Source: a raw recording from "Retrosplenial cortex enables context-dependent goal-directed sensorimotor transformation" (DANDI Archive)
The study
Thirsty head-fixed mice learn to lick for water after a brief deflection of one whisker, but only while one of two background noises plays; licking after a tone is always rewarded. The authors ask how context changes the flow of cortical activity from sensation to movement.

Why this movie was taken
It samples activity in awake mouse RD045, in brown noise (whisker not rewarded). Left dorsal cortex is seen through the skull; single cells are not resolved. GCaMP6f in layer 2/3 excitatory neurons (line inferred): brighter means more population calcium, though blood volume also alters brightness. One panel: dF/F minus each pixel's 25th percentile, -2.7% (black) to +3.7% (white), without haemodynamic or motion correction. 200 frames, 0-29.85 s, each averaging 15 raw frames (0.15 s); stated pixel 27.8 µm. Anterior right, lateral up, midline bottom; top right corner is outside the brain. Events: whisker deflections at 2.9 s (first lick ~3.3 s, no water), 19.5 s and 28.3 s (no lick response); no-stimulus trial at 10.2 s (no lick response). Other movements are unlisted. Approximate positions (x from left, y from top, %): whisker S1 (36,42), whisker S2 (34,26), auditory (26,18), tongue/jaw S1 (61,41), tongue/jaw M1 (74,52), anterolateral motor (80,66), whisker M1/M2 (70,81), retrosplenial (43,90).

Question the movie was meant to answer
Does cortical brightness change around the whisker deflections, the lick or at other times, and if so where and when?

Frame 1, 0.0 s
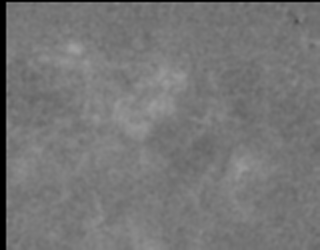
The layer 2/3 excitatory neurons of the left dorsal cortex are the system here, and their pooled GCaMP6f signal reports calcium entering active cells and their processes. From other work, a whisker deflection reaches the contralateral whisker S1 through brainstem and thalamus within tens of milliseconds, then spreads to whisker S2 and whisker motor cortex. Licking recruits tongue/jaw sensory and motor areas and anterolateral motor cortex. The experiment asks whether context gates that route: in brown noise the deflection earns no water, so sensory cortex could still respond while the signal passes less readily to the areas that drive licking.

At present the cortex is in quiet, ongoing activity, 2.9 s before the first deflection. Most areas sit near their 25th-percentile baseline, with only weak, patchy elevations: a small spot in or near auditory cortex, a broken cluster around and anterior to whisker S1, and a patch near anterolateral motor cortex. The auditory spot could reflect the continuous noise, and the others spontaneous firing or small unlisted movements, but one frame cannot decide. Blood volume is uncorrected, so differences this small, probably under 1%, need not be neuronal.

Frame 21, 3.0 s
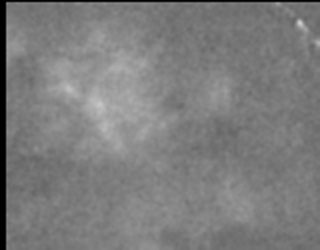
Whisker S1 and S2 now become active together, about 0.1 s after the deflection and before the first lick at ~3.3 s. Both areas were near baseline at 2.5 s; now a broad rise of about 1% covers them, strongest along S1's posterior side, with a fainter patch near whisker M1/M2. This fits touch input reaching S1 and spreading to S2 and perhaps whisker motor cortex, the order reported in mice trained to detect a whisker deflection (PMC8285666), even though brown noise makes the touch unrewarded. Anterolateral motor cortex shows no clear rise yet.

One trial cannot prove that the touch caused it. S1's medial border and surroundings were active at 0.5 s, though more weakly, and around 2.0 s an arc ran from posterior cortex past tongue/jaw areas toward anterolateral motor cortex, with retrosplenial activity, then faded within half a second. Those unprompted episodes probably reflect spontaneous activity or unlisted movements. The brain's anterolateral edge also brightened sharply, suggesting a small shift that could contribute. The earlier auditory spot faded while the noise continued, so a sustained noise response now looks unlikely.

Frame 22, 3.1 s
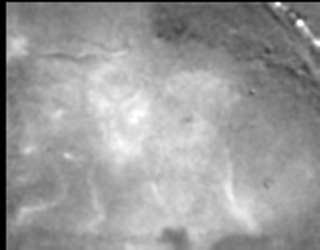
Within one 0.15 s step, brightness rises across most of the dorsal cortex, at or just before the first lick (~3.3 s), probably mixing calcium with movement-linked blood changes. Whisker S1 is strongest (about 2.9%), in several patches. Tongue/jaw S1 and the cortex between it and the midline rise more evenly, retrosplenial cortex and whisker M1/M2 step up as much as S1, anterolateral motor cortex rises by about 1%, and far anterolateral cortex stays low. This fits touch input joining a wider movement state as the mouse prepares to lick, with tongue and jaw probably already moving. So the unrewarded context did not block licking here, but one trial cannot show that S1 drove it.

The diffuse part need not be neuronal. A mouse expressing calcium-insensitive GFP (inferred from the line) shows a similar one-step rise before licking in this task, strongest near the midline. Here bright streaks without dark partners converge on the midline, probably draining veins losing blood, as reported when mice start to run (PMC11931294). One lies beside whisker M1/M2, so its peak is weak evidence for firing. Paired light-dark edges laterally show the brain shifting too. The whisker S1 patches, unlike anything in that GFP mouse, are better evidence for calcium.

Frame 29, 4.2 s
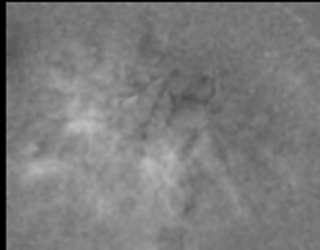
Around the first lick (~3.3 s), activity shifts from whisker cortex into sensorimotor cortex closer to the midline. At 3.3 s whisker S1 and S2 peak while patches strengthen near tongue/jaw S1 and medial to it. By 3.5–3.6 s whisker cortex is already weaker, while the medial patch saturates the scale and widens. That patch touches tongue/jaw S1 but centres toward the midline, where mouse maps place limb S1, so paw or body movement and its sensory feedback probably join the licking. Anterolateral motor cortex and tongue/jaw M1 rise only modestly, no more than movement-linked blood changes could produce, so the strongest signal probably reflects movement more than the decision to lick.

The surge holds to about 3.8 s, has only begun to fall at 3.9 s and is mostly gone by 4.2–4.4 s. GCaMP6f could fall this fast as firing stops, but blood is arriving over the same interval and probably steepens the drop. At 4.2 s weak patches remain in posterior and medial cortex, while dark, vessel-shaped lines appear around tongue/jaw S1. Blood inflow about a second after activity probably absorbs light there, so this dip need not mean neuronal suppression.

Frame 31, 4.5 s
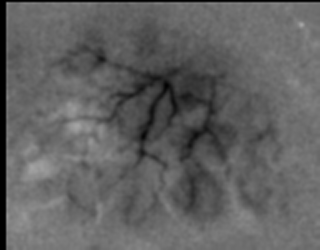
Blood now dominates the signal: the surface arteries over sensorimotor cortex are dilating about a second after the surge around the first lick. Between 4.2 and 4.5 s faint lines deepen into a connected tree that tapers from lateral cortex toward the midline, across whisker S2, the anterior side of whisker S1 and the area around tongue/jaw S1. That layout and speed suggest middle cerebral artery branches. The vessels darken without matching bright edges, so widening explains them better than brain movement.

Probably, signals from active neurons such as nitric oxide and potassium relaxed arteriolar muscle, and dilation then travelled upstream through the vessel walls. More haemoglobin absorbs more light. The tissue darkens diffusely too, including medial to tongue/jaw S1, near the earlier peak, which fits local blood supply following activity, although arousal or movement could also contribute. Patches posterior to whisker S1 stay bright, perhaps from continuing activity there. The dimming elsewhere cannot be read as neuronal silence.

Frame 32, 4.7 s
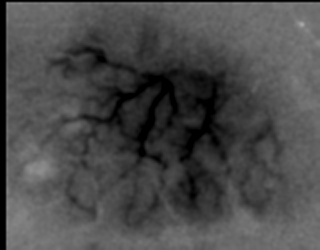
The arterial dilation deepens and spreads within 0.15 s, about 1.4 s after the first lick. The middle cerebral artery branches between whisker S2, whisker S1 and tongue/jaw S1 now reach the display floor, so some of their apparent thickening is clipping. Finer branches also emerge, posterior to whisker S1 and anteriorly around tongue/jaw M1 and anterolateral motor cortex, while the tissue between them dims. Smooth muscle is probably relaxing along the whole tree, and the tissue dimming fits blood filling smaller vessels below the surface.

The dilation reaches motor areas where calcium rose only modestly, so local demand alone may not explain it; conducted dilation or movement-related arousal could contribute. Cortex near the midline dims much less, suggesting a response concentrated in this arterial territory.

The patches just posterior to whisker S1 have largely faded, through falling calcium, added blood or both. A more posterior patch, probably in visual cortex, stays bright and may still be active.

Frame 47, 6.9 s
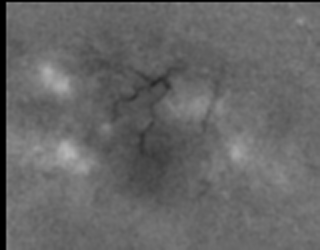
The vascular response peaks and largely reverses, and focal neuronal activity becomes readable again. About 1.8 s after the first lick (5.1 s), the core of the middle cerebral artery territory reaches the display floor, tissue included. The tissue lightens again by 5.4 s, no faster than blood clears in a GFP-expressing mouse doing this task, so blood alone could explain it. From 5.4 to 6.2 s the darkening recedes from the anterior side but lingers around and posterior to whisker S1. By 6.6 s only thin arterial traces and diffuse tissue dimming remain, as smooth muscle probably regains tone and blood volume falls.

Posterior cortex, probably visual and auditory-adjacent, becomes active in a large patch at 6.3–6.5 s while the tree beside it is still dark, and fades by 6.6 s. Tongue/jaw S1 brightens by 6.2 s, dims at 6.6 s and brightens again now. Between 6.8 and 6.9 s, patches also appear medial to tongue/jaw M1 and at two sites posterior to whisker S1, probably near visual and parietal association cortex. This speed and focal pattern favour calcium over uneven blood clearance. No task event falls here, so orofacial movement with sensory feedback, or spontaneous activity, could explain it.

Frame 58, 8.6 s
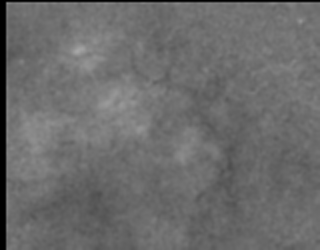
The cortex returns to low-amplitude, shifting activity without a task event, as the last of the vascular response clears. The arterial tree between whisker S2 and tongue/jaw S1 fades sharply by 7.2 s, and the dark tissue medial to whisker S1 recovers by 7.5 s. A short arterial segment lingers and then weakens, so arteriolar tone is probably near baseline.

Tongue/jaw S1 stays active from 7.2 to 8.0 s as two spots, possibly one active zone divided by a vessel, while a broad posterior patch, probably visual or parietal, peaks and then spreads thin. From 7.8 s, cortex medial to tongue/jaw S1, likely limb S1, joins in. By 8.6 s tongue/jaw S1 has faded, whisker S1 is elevated, and a focus appears between auditory cortex and whisker S2.

This shift could reflect small face, paw and whisker movements, or spontaneous activity. Whisker S1 rising without a deflection weakens any touch-specific reading of its 3.0 s response, though this rise is slower and weaker.

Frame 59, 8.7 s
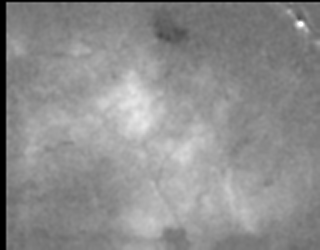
Whisker S1 holds the strongest focus in an abrupt, widespread rise that no deflection or recorded lick explains. Within one 0.15 s step, the weak whisker S1 elevation strengthens into a patch reaching toward whisker S2. Cortex medial to tongue/jaw S1, probably limb S1, forms a second focus, while retrosplenial cortex and the area around whisker M1/M2 rise more diffusely by about as much. Anterolateral motor cortex rises by about 1%, no more than the cortex as a whole, and the focus between auditory cortex and whisker S2 weakens relative to its surroundings. The two foci favour calcium. The diffuse part resembles the step that a GFP-expressing mouse shows before licking, so blood displaced by movement probably contributes.

The pattern resembles 3.1 s, so an unlisted bout of whisking and body movement probably began here, though spontaneous activity or arousal could also contribute. It shows that the broad spread seen then does not require a deflection.

The brain is probably shifting too, as its anterolateral edge brightens. The streak beside whisker M1/M2, probably a draining vein, returns; neither it nor the sharply bounded dark patches at the lateral and midline sides should be read as neuronal activation or suppression.

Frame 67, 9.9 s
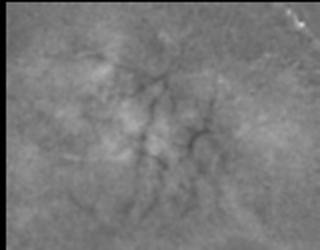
The surge that began with whisker S1 strongest runs its course without a listed event and is followed by another arterial dilation. Whisker S1 peaks at 8.9 s, and by 9.2–9.3 s the strongest activity has moved to cortex medial to and touching tongue/jaw S1, probably limb S1, with an arm reaching toward tongue/jaw M1. That patch weakens at 9.4 s but stays strong to 9.6 s, with weaker activity in whisker S1 and posterior to it. It then halves by 9.8 s and is nearly gone now, as firing probably stops and blood arrives.

This repeats the order seen around the first lick, so that sequence needs neither a deflection nor a recorded lick. A whisking and body-movement bout with sensory feedback is likely: embossed vessel edges in anterolateral cortex show the brain shifting at 8.9–9.5 s, which also obscures anterolateral motor cortex.

Arterial branches appear by 9.8 s and deepen now, about a second after the surge began. That delay fits activity-linked dilation, although movement or arousal could drive both. The added blood will also complicate the no-stimulus trial at 10.2 s.

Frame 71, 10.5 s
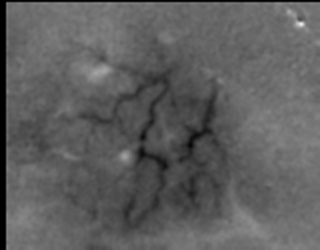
The arterial dilation that followed the 8.7 s surge now dominates, and it began before the no-stimulus trial at 10.2 s, so the trial did not cause it. The same middle cerebral artery branches darken steadily from 9.9 s. By 10.5 s finer branches around and posterior to whisker S1 stand out, and the tissue dims too, including cortex medial to tongue/jaw S1, where the surge was strongest. This repeats the timing after the first lick, which supports activity-linked dilation, although arousal could contribute.

Two neuronal populations probably stay active through the added blood. A focus near whisker S2, on its auditory side, strengthens by 10.2 s and then weakens. A patch medial to whisker S1 rises within one step at 10.2 s, then shrinks to a compact spot. Such quick, local rises favour calcium. No whisker was deflected, so spontaneous activity or small movements are likelier than touch, and the match to trial time may be chance. Whisker S1's dimming cannot be read as silence.

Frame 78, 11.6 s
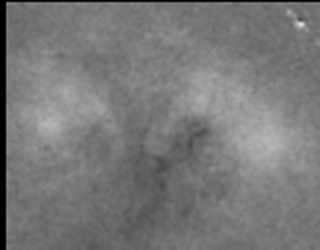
The arterial dilation peaks and then reverses as tongue/jaw motor cortex becomes active, followed by tongue/jaw S1. The middle cerebral artery territory is darkest at 10.7–11.0 s, about 2 s after the surge began, matching the first cycle. It then clears from its lateral side, leaving faint traces medial to tongue/jaw S1, probably as arteriolar tone returns.

Between tongue/jaw M1 and anterolateral motor cortex, outside the darkest territory, a patch grows from 10.7 s. A band joins it to tongue/jaw S1 by 11.3 s, and S1 brightens sharply at 11.4 s before softening. Motor cortex leading could mean a small tongue or jaw movement with sensory feedback, or an unlisted lick, but added blood may have hidden an earlier S1 rise.

The foci near whisker S2 and medial to whisker S1 faded by 10.8 s. Cortex posterior to whisker S1, probably lateral visual or auditory-adjacent, brightens within 0.3 s, faster than blood clearance alone would suggest. No deflection explains either rise.

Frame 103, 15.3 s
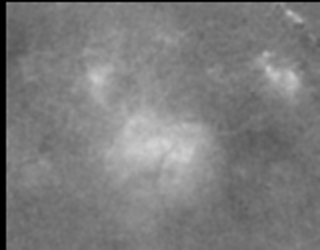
The cortex clears the second vascular response while posterior cortex is strongly active, quietens, then produces a strong focal surge without a listed event. Posterior cortex, probably visual and auditory-adjacent, reaches about 2% at 11.7 s, holds it to 12.6 s and lingers to 13.5 s; tongue/jaw S1 and frontal motor cortex stay active beside it until about 12.8 s. The arterial traces are gone by 12.2 s, leaving diffuse tissue darkening that largely recovers by 12.8 s. Activity then extends from whisker S1's medial side toward likely limb S1, and fades by 14.1–14.3 s without a clear arterial tree following, perhaps because weaker activity drives less dilation.

At 14.7 s tongue/jaw S1 and M1 are active together as an arc, without heavy blood masking, and at 14.9 s its anterolateral motor end is strongest. This supports their linkage.

From 15.0 s, cortex medial to whisker and tongue/jaw S1 becomes active, with a brief retrosplenial rise; by 15.3 s it is strong, with a focus near whisker S2. Probably the mouse moved its limbs or body, with sensory feedback. The brightened brain edge and nearby vessel-like lines suggest brain shift, so the sharp anterolateral patch and the darkening around tongue/jaw M1 are weak evidence for neuronal change.

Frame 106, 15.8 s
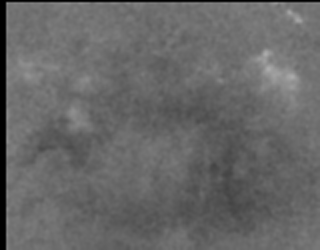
The surge in cortex medial to whisker and tongue/jaw S1 collapses within about half a second, as layer 2/3 firing there probably falls and calcium is cleared. The patch roughly halves by 15.5 s, shrinks toward its centre and is nearly gone by 15.8 s. The focus near whisker S2 fades in parallel, so both areas probably lost a shared drive, such as feedback from a brief movement.

Cortex posterior to whisker S1 darkens between 15.5 and 15.6 s, and a band from tongue/jaw M1 toward whisker M1/M2 deepens. Both are diffuse, without the branching arterial tree seen earlier, and they arrive sooner after the surge than either dilation did. Reduced firing is therefore plausible, though early blood inflow or brain shift could contribute. A small focus lateral to the posterior dark zone emerges by 15.8 s, so activity does not fall everywhere.

The anterolateral patch keeps its sharp outline while the other foci decay, which makes it still less convincing as neuronal activity.

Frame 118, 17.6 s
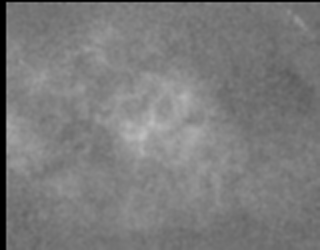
Tongue/jaw S1 and then frontal motor cortex become active without a listed event, and activity afterwards moves back into somatosensory cortex. After a diffuse dimming at 16.1 s, a compact focus beside tongue/jaw S1 and a broader, weaker patch between tongue/jaw M1 and anterolateral motor cortex are both present by 16.4 s. The S1 focus peaks at 16.5 s, near 2%, while the frontal patch keeps growing to 17.1 s, so activity comes to lie farther anterolaterally, in an arc reaching the motor areas. The arc weakens by 17.4 s, and now whisker S1's anteromedial side and tongue/jaw S1 are brightest while frontal cortex is near baseline. Orofacial movement with sensory feedback, perhaps an unlisted lick, is likely. The S1 focus peaks about 0.6 s before frontal cortex, opposite to the order near 11.4 s, but both begin too closely together to show which drives the other.

Cortex posterior to whisker S1 stays dark to about 17.0 s, brightens for one step at 17.1 s, darkens again and then recovers as probable visual cortex brightens. Its persistence fits added blood or reduced firing, but no branching arterial tree appears, and the brief reversal is too fast for blood alone. The anterolateral patch vanished by 16.1 s, when diffuse dimming was widespread, so its cause remains unclear.

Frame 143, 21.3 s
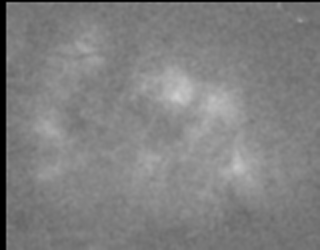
Whisker S1 and S2 rise briefly after the second unrewarded deflection (19.5 s), on top of activity already under way. Whisker S1's anteromedial side and a compact posterolateral focus are active by 18.1 s. Whisker S1, S2 and probable visual cortex then surge, peaking at 18.9 s with a band toward whisker M1/M2, and retrosplenial cortex peaks by 19.1 s, probably with whisking or body movement. This has nearly halved by 19.4 s. At 19.5 s whisker cortex begins to rise again, and at 19.7 s a compact patch covers whisker S1 and its anteromedial border, up to 1.3% above 19.4 s, with a smaller S2 patch and a faint band toward whisker M1/M2. The brain edge barely changes. This time and place fit touch, although ongoing activity could rebound by chance. The patch fades by 20.1 s, whereas 0.7 s after the first deflection sensorimotor cortex was still surging; no comparable lasting spread follows, consistent with no lick.

Cortex around and posterior to whisker S1 darkens from 20.3 to 20.7 s. Its delay fits blood inflow, though without an arterial tree reduced firing is possible.

Activity between tongue/jaw S1 and M1 strengthens from 20.6 s. By 21.3 s separate foci lie posterolateral to tongue/jaw S1, between S1 and M1, and medial to M1, with weaker auditory and visual patches. Unlisted orofacial movement is likelier than delayed touch.

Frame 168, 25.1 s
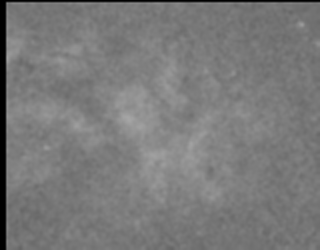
Orofacial and frontal activity subsides, whisker cortex becomes active briefly, and auditory cortex then produces a focal burst, all without a listed event. By 21.9 s the foci around tongue/jaw S1 and M1 have gone and cortex around M1 darkens, then spreads diffusely toward anterolateral motor cortex. Reduced firing or added blood could explain this; no arterial tree appears. Whisker S1 and the cortex just medial to it brighten by 22.5 s, probably through whisking or spontaneous activity, then fade to near baseline by 23.9 s.

At 24.4 s auditory cortex rises strongly while most of the remaining cortex stays quiet; only a faint trace is left now. Its rapid rise and fall and confined position favour calcium, and the dark line through it is probably a surface vessel dividing one active zone. Steady brown noise alone would not explain such a transient. A brief unlisted sound is plausible, as is spontaneous firing. Weak, patchy activity in and medial to whisker S1 now shows no comparable spread into motor cortex.

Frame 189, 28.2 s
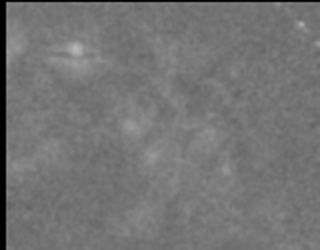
Cortex medial to whisker and tongue/jaw S1, probably limb S1, produces another strong surge without a listed event. Diffuse activity there, strongest at 25.2 s, thins by 26.1 s, leaving a focus on whisker S1's medial side. By 26.7 s the surge extends toward retrosplenial cortex. It then spreads weakly into whisker S1, S2 and tongue/jaw S1 as it collapses to weak patches by 27.2 s, quickly enough to favour calcium. Limb or body movement with sensory feedback is likely; frontal cortex barely joins.

No arterial tree is visible 1.5 s later, only diffuse dimming at 27.6–27.9 s. After the 15.3 s surge, this is further evidence that strong medial activity alone does not visibly dilate the middle cerebral branches; wider activity or arousal may be needed.

Auditory cortex is darkest at 25.8 s, about 1.2 s after its burst peaked, which fits local blood inflow, though a second dark zone posterior to whisker S1 suggests reduced firing could contribute. Auditory cortex then reactivates weakly from about 26.9 s, dips at 27.5 s and rises again, most strongly now. It began before the 28.3 s deflection, so touch did not start it; whisker S1 holds only a small spot.

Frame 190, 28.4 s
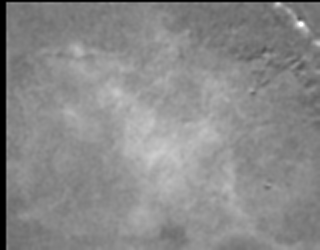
Activity rises across sensorimotor cortex in one 0.15 s step, just as the third unrewarded deflection (28.3 s) arrives. Unlike at 19.5 s, whisker cortex was nearly quiet beforehand, so this timing fits a touch response better. Whisker S1 rises by about 1%, with a focus between S1 and S2, but the broader and larger rise lies anteromedial to S1, probably into limb S1, with an arm toward tongue/jaw S1. A fainter band nears whisker M1/M2, and a spot posterior to whisker S1 also appears. The auditory focus gains little more than its surroundings, so it is probably a separate event.

S1 does not clearly lead here, so touch may have coincided with or evoked whisking and body movement. Part of the rise, about 0.7% across the whole cortex, need not be calcium, because a GFP-expressing mouse in this task shows similar steps. The brightened brain edge and embossed anterolateral vessels show the brain shifting, as at 8.7 s; the midline dark patches are therefore doubtful as suppression. Anterolateral motor cortex rises no more than this diffuse part and no lick is recorded, so the spread at 3.1 s need not have been preparation to lick.

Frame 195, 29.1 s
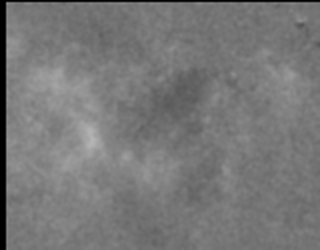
Whisker S1 strengthens briefly after the third deflection, then activity retreats into posterior cortex without recruiting anterolateral motor cortex. By 28.5 s a focus in whisker S1 and a patch medial to it, probably limb S1, are strongest, with a weaker spot posterior to S1; all are fading by 28.7 s. The S1 focus makes touch input more plausible than at 28.4 s, but the simultaneous medial patch still fits body movement. Unlike the first deflection, no sustained sensorimotor surge follows, consistent with no lick.

At 28.8 s a compact focus appears posteromedial to whisker S1, probably in parietal or higher visual cortex, and weakens by 29.1 s. It could be delayed spread of touch activity, but similar posterior foci arose without touch.

Cortex between whisker and tongue/jaw S1 darkens from 28.9 s. Early blood inflow or reduced firing could explain this; no arterial tree is visible. The anterolateral patch returns and fades with the bright brain edge, so brain displacement probably contributes to it.

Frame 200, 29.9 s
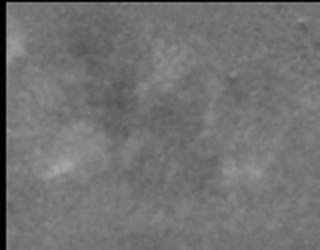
Whisker S1 and auditory cortex dim about a second after their last active phase, while weak activity continues in posterior and frontal cortex. The darkening between whisker and tongue/jaw S1 spreads by 29.4 s across whisker S1 and laterally into auditory cortex, then lifts on its anterior side. Both areas were active around 28.2–28.5 s, so local blood inflow is plausible. No arterial tree appears, so reduced firing could also contribute.

The posterior focus nearly vanishes at 29.3 s and returns weakly by 29.4 s. By 29.9 s activity is strongest farther posteromedially, probably in visual cortex. Two faint foci between tongue/jaw M1 and whisker M1/M2 appear by 29.6 s, and retrosplenial cortex rises only briefly at 29.7 s. These fit spontaneous activity or small movements.

The third deflection therefore leads to no late motor surge. Across the recording, whisker S1 rises within about 0.3 s of each deflection, but only the first is followed by a sustained surge and a lick. Similar surges arose without touch, so this recording alone cannot isolate context gating.

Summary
Layer 2/3 excitatory neurons carry touch, movement and spontaneous activity across connected cortical areas, and blood changes mix with their calcium signal, then hide part of it. After the first deflection (2.9 s), whisker S1 and S2 rose at 3.0 s. Brightness rose widely by 3.1 s, then centred at 3.5–3.8 s on cortex medial to tongue/jaw S1, probably limb S1, just after the first lick (~3.3 s). Middle cerebral artery branches dilated from 4.2 s, darkened the territory most at 5.1 s and largely recovered by 6.9 s.

A similar surge began at 8.7 s without a listed event and was followed by dilation peaking at 10.7–11.0 s. Later activity was mostly regional: posterior cortex at 11.7–12.6 s, medial sensorimotor surges at 15.3 and 26.7 s, orofacial and frontal activity at 11.4, 16.4–17.1 and 21.3 s, a whisker, visual and retrosplenial surge at 18.9 s, and an auditory burst at 24.4–24.6 s. The second deflection (19.5 s) was followed by a brief whisker S1 and S2 rise at 19.7 s, on top of fading activity, and the third (28.3 s) by a brief sensorimotor rise. The recording ended with weak posterior and frontal activity.

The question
The movie answers this partly. Whisker S1 brightens within about 0.3 s of every deflection: with S2 at 3.0 s, with a smaller S2 patch at 19.7 s, and with medial sensorimotor cortex at 28.4–28.5 s. Around the lick (~3.3 s), brightness was high almost everywhere and strongest medial to tongue/jaw S1, with only modest rises in tongue/jaw M1 and anterolateral motor cortex. Strong changes also occur at other times (8.7–9.6, 11.7–12.6, 15.3, 18.9, 24.6 and 26.7 s), so cause cannot be assigned on single trials. The diffuse steps of about 1% at 3.1, 8.7 and 28.4 s resemble those in a GFP-expressing mouse, so blood and movement probably contribute; the S1 and medial foci are better evidence for calcium. Darkening at 4.2–6.2 and 9.8–11.6 s is largely vascular, as a similar arterial tree darkens in the GFP mouse after licking. Three deflections, one lick and no matched rewarded-context trials cannot test gating.

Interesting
1. Arterial dilation appeared after the two widespread surges (4.7, 10.5 s), but no tree followed the medial surges at 15.3 and 26.7 s or the broad, weaker one at 18.9 s. Dilation may need stronger recruitment, movement or arousal. The difference is clear; its cause is uncertain, with so few cases. Test: haemodynamic imaging at an isosbestic wavelength, with pupil and body video.

2. The 8.7 s surge repeated the sequence around the lick, from whisker S1 to cortex medial to tongue/jaw S1, without deflection or recorded lick. A shared whisking-to-body movement programme could explain both. Confidence is moderate for the similarity and low for the cause, as brain shift and probable venous blood changes accompanied both. Test: motion- and blood-corrected imaging aligned to whisker and paw tracking across many bouts.

3. Auditory cortex burst almost alone at 24.4–24.6 s during continuous noise, was darkest at 25.8 s, reactivated from 26.9 to 28.4 s, then dimmed. Unlisted sounds or spontaneous events are possible. Calcium is likely; the trigger is unknown. Test: record sound in the rig and compare silence with both noises.

